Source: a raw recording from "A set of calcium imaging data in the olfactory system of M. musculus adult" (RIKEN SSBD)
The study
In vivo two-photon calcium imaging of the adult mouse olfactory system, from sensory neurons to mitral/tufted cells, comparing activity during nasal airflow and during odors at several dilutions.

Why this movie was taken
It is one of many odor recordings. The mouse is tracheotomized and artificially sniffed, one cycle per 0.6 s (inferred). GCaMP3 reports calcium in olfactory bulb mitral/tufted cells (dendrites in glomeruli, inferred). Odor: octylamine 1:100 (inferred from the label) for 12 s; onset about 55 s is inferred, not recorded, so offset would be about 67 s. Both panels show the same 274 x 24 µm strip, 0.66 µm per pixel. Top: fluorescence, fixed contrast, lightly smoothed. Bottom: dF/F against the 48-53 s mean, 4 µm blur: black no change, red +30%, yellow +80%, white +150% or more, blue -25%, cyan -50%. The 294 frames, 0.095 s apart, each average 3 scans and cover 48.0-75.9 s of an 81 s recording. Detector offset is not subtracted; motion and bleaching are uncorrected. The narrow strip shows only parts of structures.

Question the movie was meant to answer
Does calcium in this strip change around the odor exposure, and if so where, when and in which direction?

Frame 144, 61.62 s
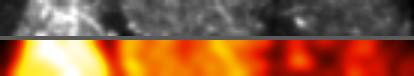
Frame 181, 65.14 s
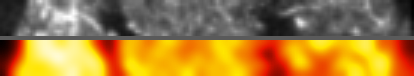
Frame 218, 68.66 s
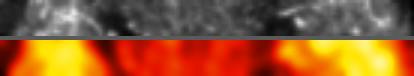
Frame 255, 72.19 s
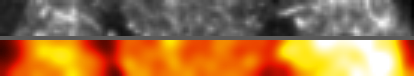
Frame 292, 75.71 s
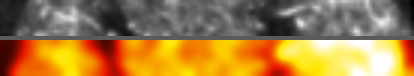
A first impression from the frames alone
Sniff-paced bursts move from nearly in phase to nearly half a cycle apart, and the shift outlasts the odor. Seen, from the frame-by-frame readings in the notes: the first and middle territories peak almost together before odor; with odor the middle lags by about 0.1 s and the far by about 0.2 s; after offset both lag the first by about 0.3 s of a 0.6 s cycle. At 75.80 s the middle and far crest while the first is near its trough. Known: odors can shift mitral/tufted firing phase within a sniff. Unexplained: the lag is largest after the inferred offset. Inference: weaker receptor drive that takes longer to reach threshold, or rhythmic inhibition from the first glomerulus releasing the others in its trough.

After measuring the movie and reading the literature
Glomeruli jump in sniff timing when odor stops
In one small strip of mouse olfactory bulb, three patches brighten with every artificial sniff, and in all four repeats two of them jump to a later moment of the sniff within two to three sniffs of the apparent end of the odor, then stay nearly opposite to the third for at least 8 seconds.

Tests that the cause needs but that could not be run: nasal airflow, an odor-sensor trace, air-only trials and receptor-terminal imaging. Stimulus times are not recorded. What follows establishes a timing change, not its cause.

The strip holds three territories, probably three glomeruli, each pulsing with the artificial sniff. The first reader claimed that their pulses go from almost together to almost half a cycle apart, most strongly after the odor. The pixels confirm this in 4 of 4 trials, all of one field and one odor. In air the middle follows the first by 7-26 ms, late in odor by 90-108 ms, at the end by 259-284 ms. The far has no measurable rhythm in air, lags 200-216 ms late in odor and 318-347 ms at the end. Troughs and steepest rises agree with peaks.

The change is a jump. Near 67 s all traces fall for about one cycle. By 0.6-1.6 s later, middle and far have moved; over a longer window the middle is 146-158 ms later and the far 91-114 ms later, while the first differs by 2 ms or less. Pairs of windows that do not cross offset differ by 31 ms at most. The first is not perfectly steady: it is 9-41 ms late just after offset, then advances by up to about 50 ms. That advance, rather than further movement of the others, explains most of the later widening. Likewise, the middle's lag during odor is mostly the first advancing.

Averaging three scans cannot create this: simulated lags were recovered within 5 ms. Saturation, motion and indicator decay are also excluded.

The first reader's mechanisms are not well supported. Weaker drive does not explain a doubled lag at matched amplitude or a far rhythm that grows. Inhibition by the first should fade as the first fades, yet lag rises, although both simply trend in time. I prefer loss of an early inhalation-locked drive that leaves a late persistent one, at about 35%. The early phase of the difference vector suits it but is no independent proof, and the second harmonic gives no support. Nearly as likely, octylamine held in the nose is diluted by clean inhaled air and rises again in the other half-cycle; a published study using artificial inhalation attributes post-odor transients to incomplete clearance.

The nearest paper I opened, PMC7378796, shows sniff phase changing with excitation during odor. The jump at offset is what remains as possibly new. The likely source paper could not be read and may plot these very traces.

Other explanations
1. Residual odor with reversed delivery (about 28%). Clean inhaled air dilutes odor at the epithelium and it re-desorbs or returns in the other half-cycle. For: abrupt, tied to the apparent switch, same direction in two glomeruli, octylamine likely lingers. Against: the first, also still raised, shifts 41 ms at most. No flow or odor trace.

2. Rhythmic lateral inhibition from the first (about 10%). For: near antiphase, abrupt. Against: lag rises as the first's rhythm falls (correlation -0.62 to -0.90 in 4 of 4 trials); windows overlap and both trend in time, so this is weak. Unseen glomeruli could still inhibit.

3. Weaker receptor drive reaching threshold later (about 12%). For: in awake units, timing changes with concentration and adaptation; mitral cells fire earlier when more excited. Against: lag doubles at matched middle amplitude; the far rhythm grows while lagging more; the first weakens yet advances.

4. Mitral versus tufted share of the neuropil changes (about 8%). For: their baseline sniff phases differ (269 and 150 ms). Against: phase is uniform across each territory; no cell-type label.

5. Air-stream change at the valve switch, altering flow timing or pressure (about 5%). For: all three traces collapse for about one cycle. Against: the first resumes near its old clock.

6. Imaging or processing artefact (2% or less). Averaging three scans was simulated: true lags 0, 100 and 270 ms returned 0-5, 99-100 and 267-270.

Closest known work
Nearest opened: PMC7378796. Putative mitral cells advance within the sniff with excitation (269 to 207 ms) while tufted cells hold. Same: sniff phase depends on odor drive. Differs: single cells during odor; passages read report no jump at offset. What is left as new: the jump at odor offset and the near-antiphase state that follows.
PMC6597857 (opened in part): artificial inhalation at 0.25 Hz; small transients just after odor attributed to incomplete clearance. Same: persistence after odor. Differs: no phase jump in passages read.
PMC4672005 (opened in part): temporal profiles change alike with concentration and adaptation. Differs: awake units, no post-odor antiphase in passages read.
PMC8059884 (opened in part): glutamate input varies in latency, some signals decay slowly after odor. Differs: no offset phase jump in passages read.
PMC6397952 (opened in part): cells responding to concentration decrements. Differs: sniff spike count, not phase.
Not opened: Iwata et al. 2017 (not open); PMC3761593, Patterson et al. 2013, odor afterimage by title (tried).

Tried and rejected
Rejected: saturation (unsaturated pixels only), motion (under 0.1 px), duplicate frames, indicator decay (troughs and rises agree), pump drift (period 595-601 ms in all epochs), slow drift (16 null pairs, -30 to +19 ms), three-scan averaging (simulated), weak-amplitude bias.
Not decisive: the difference-vector test for two drives (repeatable by construction) and the second-harmonic test (no support).
My own overstatement corrected: the first is not fixed to 2 ms throughout; that holds for 69.5-73 s only, with 9-41 ms delay just before and up to about 50 ms advance by the end.
The excerpt stops at 75.9 s, so the end of the state was not seen. One script failed (replaced by); two searches were refused.

